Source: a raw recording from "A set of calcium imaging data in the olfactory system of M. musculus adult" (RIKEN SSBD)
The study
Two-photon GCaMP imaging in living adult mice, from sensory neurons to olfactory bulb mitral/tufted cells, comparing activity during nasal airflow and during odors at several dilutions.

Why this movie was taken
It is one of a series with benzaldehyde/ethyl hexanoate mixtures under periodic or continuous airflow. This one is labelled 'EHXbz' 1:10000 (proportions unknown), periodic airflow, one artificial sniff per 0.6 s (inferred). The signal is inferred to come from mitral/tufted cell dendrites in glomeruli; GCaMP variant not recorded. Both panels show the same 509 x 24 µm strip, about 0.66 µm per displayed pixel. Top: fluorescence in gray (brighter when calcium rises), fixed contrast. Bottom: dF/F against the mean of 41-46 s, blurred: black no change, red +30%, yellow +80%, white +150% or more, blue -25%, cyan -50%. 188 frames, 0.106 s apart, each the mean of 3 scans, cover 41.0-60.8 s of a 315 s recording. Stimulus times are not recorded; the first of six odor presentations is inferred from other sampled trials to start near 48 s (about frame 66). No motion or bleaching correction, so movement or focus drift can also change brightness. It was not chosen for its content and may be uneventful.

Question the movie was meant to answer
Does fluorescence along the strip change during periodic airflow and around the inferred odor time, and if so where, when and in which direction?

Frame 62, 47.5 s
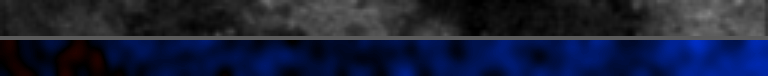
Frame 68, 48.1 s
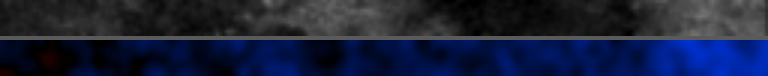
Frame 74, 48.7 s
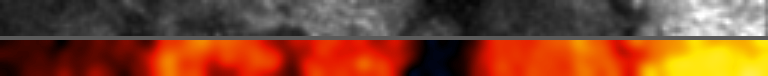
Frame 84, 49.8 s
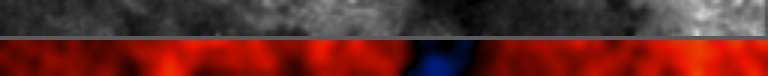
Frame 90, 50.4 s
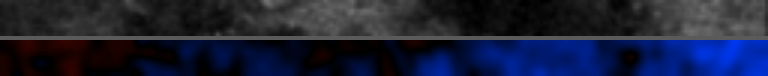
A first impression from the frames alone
The dendrites that lead the airflow rhythm lose signal during odor while both neighbours brighten. The patch is airflow-driven before odor, slightly raised at 48.3 s. It then stays at or below its mean as regions on both sides rise by tens of percent. By 49.5-49.8 s its core is about a tenth below, with sharp borders, and it is back at about its mean or above by 50.0-50.1 s. The dip is centred on the same bright core that brightens with airflow at 54.3 s, so one set of dendrites seems to have opposite signs for the two stimuli. A whole-strip focus shift would not spare both neighbours and then reverse. The patch may be a mechanosensitive, mixture-insensitive glomerulus that loses sensory drive or is inhibited. Scattered light from neighbours can only add signal, so the true dip may be larger. The notes say it rises by about a tenth in the other two recordings, so repeatability is the weak point.

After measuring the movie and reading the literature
Odor silences an airflow-driven patch for two sniffs
In one of three recordings, a small patch of mouse olfactory bulb that normally brightens with every artificial sniff missed two beats while odor lit up the tissue on both sides, then resumed on schedule; the other two recordings do not show this.

The tests that would settle this could not be run: the other five presentations, blank trials, the airflow trace and depth position are not supplied. The effect is in 1 of 3 presentations examined, and both sister recordings went against it.

Olfactory bulb glomeruli answer odor and airflow. Here a small bright structure between the middle glomerulus and a dim region brightens with each artificial sniff, swinging about 15% either side of its mean every 0.60 s. With continuous airflow the beat is nearly gone. The movie cannot tell mechanical drive from odor traces in the air.

When odor arrives at 48.7 s, the regions on either side rise by 86-168% on average while this structure stays 2-18% below its mean. The first reader saw this correctly but read it as a dip. The structure falls that low in every sniff, and the deepest point, just after 49.8 s, is an ordinary trough. What is unusual is two missing peaks: -3 and -12%, against about 10% in 30 other cycles, none of them below zero. The next beat arrives on time. Searching the whole strip, 11 of 498 overlapping box positions fall, all at this spot, and none of 143 overlapping non-odor windows is as extreme anywhere.

Could the imaging produce it? Each frame averages three scans and a sniff spans nearly six frames, so averaging does not hide beats elsewhere. Detector offset and smoothing affect the percentages, not the missing peaks. The strip cuts the structure at its lower edge, and only one presentation is excerpted. Scattered light adds signal and cannot erase peaks. Horizontal movement is excluded; vertical tracking is weak and depth unmeasured. Against my reading, the top of the patch brightens and fine texture falls 7% during odor, as defocus might cause; but texture falls as much in both recordings without a dip, and even a much stronger blur dims the core by only 3%.

In the other periodic recording, with the other mixture label, the beat largely continues; with continuous flow and the same label the structure rises about 10%. Different odorant proportions, and the lack of a beat to lose, could explain these, but both are inferences.

The best explanation is that odor removed sniff-locked drive from a patch that the mixture does not excite. Cause and mechanism are untested. The nearest paper opened, PMC8059884, already documents suppressed mitral/tufted glomeruli, in about a fifth of glomerulus-odor pairs in awake mice. What is left is the beat-by-beat loss of an airflow rhythm, seen once. The likely source, Iwata and colleagues 2017, was not readable and may already show it. I score it as a new case of a known kind.

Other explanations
1. Chance fluctuation at odor time: about 8%. For: 0 of 2 sister recordings repeat it. Against: no non-odor window anywhere in the strip is as extreme (0 of 143, overlapping).
2. Local movement or focus change: about 12%. For: no motion correction; steep vertical gradient, so a 3 px vertical shift would give -12%; during odor the patch's top brightens while its bright part dims, which flattens the gradient as a shift or blur might; fine texture drops to 0.93 of normal (non-odor 1.00±0.01); vertical tracking is weak (injected 1 px recovered as 0.19, 3 px as 0.70); a depth shift cannot be measured. Against: texture drops equally in recs 10 and 11 (0.94, 0.89), where the core does not dim; a blur strong enough to cut texture to 0.68 lowers the core only 3%; measured vertical shift 0.02 px; horizontal shift at most 0.2 px in the middle section.
3. Scattered light: present (top rows rise) but adds signal and cannot remove peaks; an assumed 3-6% correction enlarges the deficit. The residual correlates negatively with the dim region in all three recordings (r -0.66, -0.50, -0.31), which fits either local inhibition or unmodelled timing, so it was not used as evidence.
4. Aliasing or baseline phase: explains the depth after 49.8 s but not the peaks missing near frames 76 and 82.
5. Odor valve weakening the air pulse: unmeasured. Against: neighbours show two peaks about 0.6 s apart; rec 10 keeps its rhythm. However, rec 11 also shows two odor peaks about 0.6 s apart under continuous flow, so odor peaks do not prove that air pulses continued.
6. Detector undershoot: unlikely, since a dimmer gap nearer the end glomerulus rises.

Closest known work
Nearest: PMC8059884 (opened, passages): glutamate and calcium in mouse mitral/tufted dendrites. Same: odor-evoked suppression of glomerular signals, with suppressive calcium components in 21% of glomerulus-odor pairs in awake and 1.8% in anesthetized mice, usually without glutamate excitation. Left as new: a sniff-by-sniff loss of an airflow-pulse beat, not seen in the passages read.
PMC11908152 (opened, passages): mitral/tufted glomeruli, benzaldehyde among the odors; higher excitation goes with higher suppression in subsets. Differs: no sniff-phase result in passages read.
PMC7335155 (opened, passages): mixture antagonism in sensory neurons; mentions inhibitory responses in glomeruli. Differs: sensory axons and cell bodies.
PMC13116878 (opened, passages): basal glomerular activity depends partly on airflow; cites airflow responses in about 50% of glomeruli (Iwata 2017, Carey 2009). Differs: slow basal maps.
PMC6597857 (abstract only): artificial inhalation and calcium dynamics across cell types.

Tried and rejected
Dip below the normal range: rejected. Phase shift instead of loss: rejected. Effect of choosing the box after seeing it: tested by strip-wide search and by moving the box; survives. Horizontal motion: rejected, injected 3 px recovered as 2.83. Vertical motion: only weakly excluded. Defocus: texture loss is real but common to all three recordings. Scatter as cause of missing peaks: rejected in direction. Scatter slope from odor residuals: inconsistent, not used; the 3-6% values are assumed. First shift script failed on a library argument, rerun as a check.

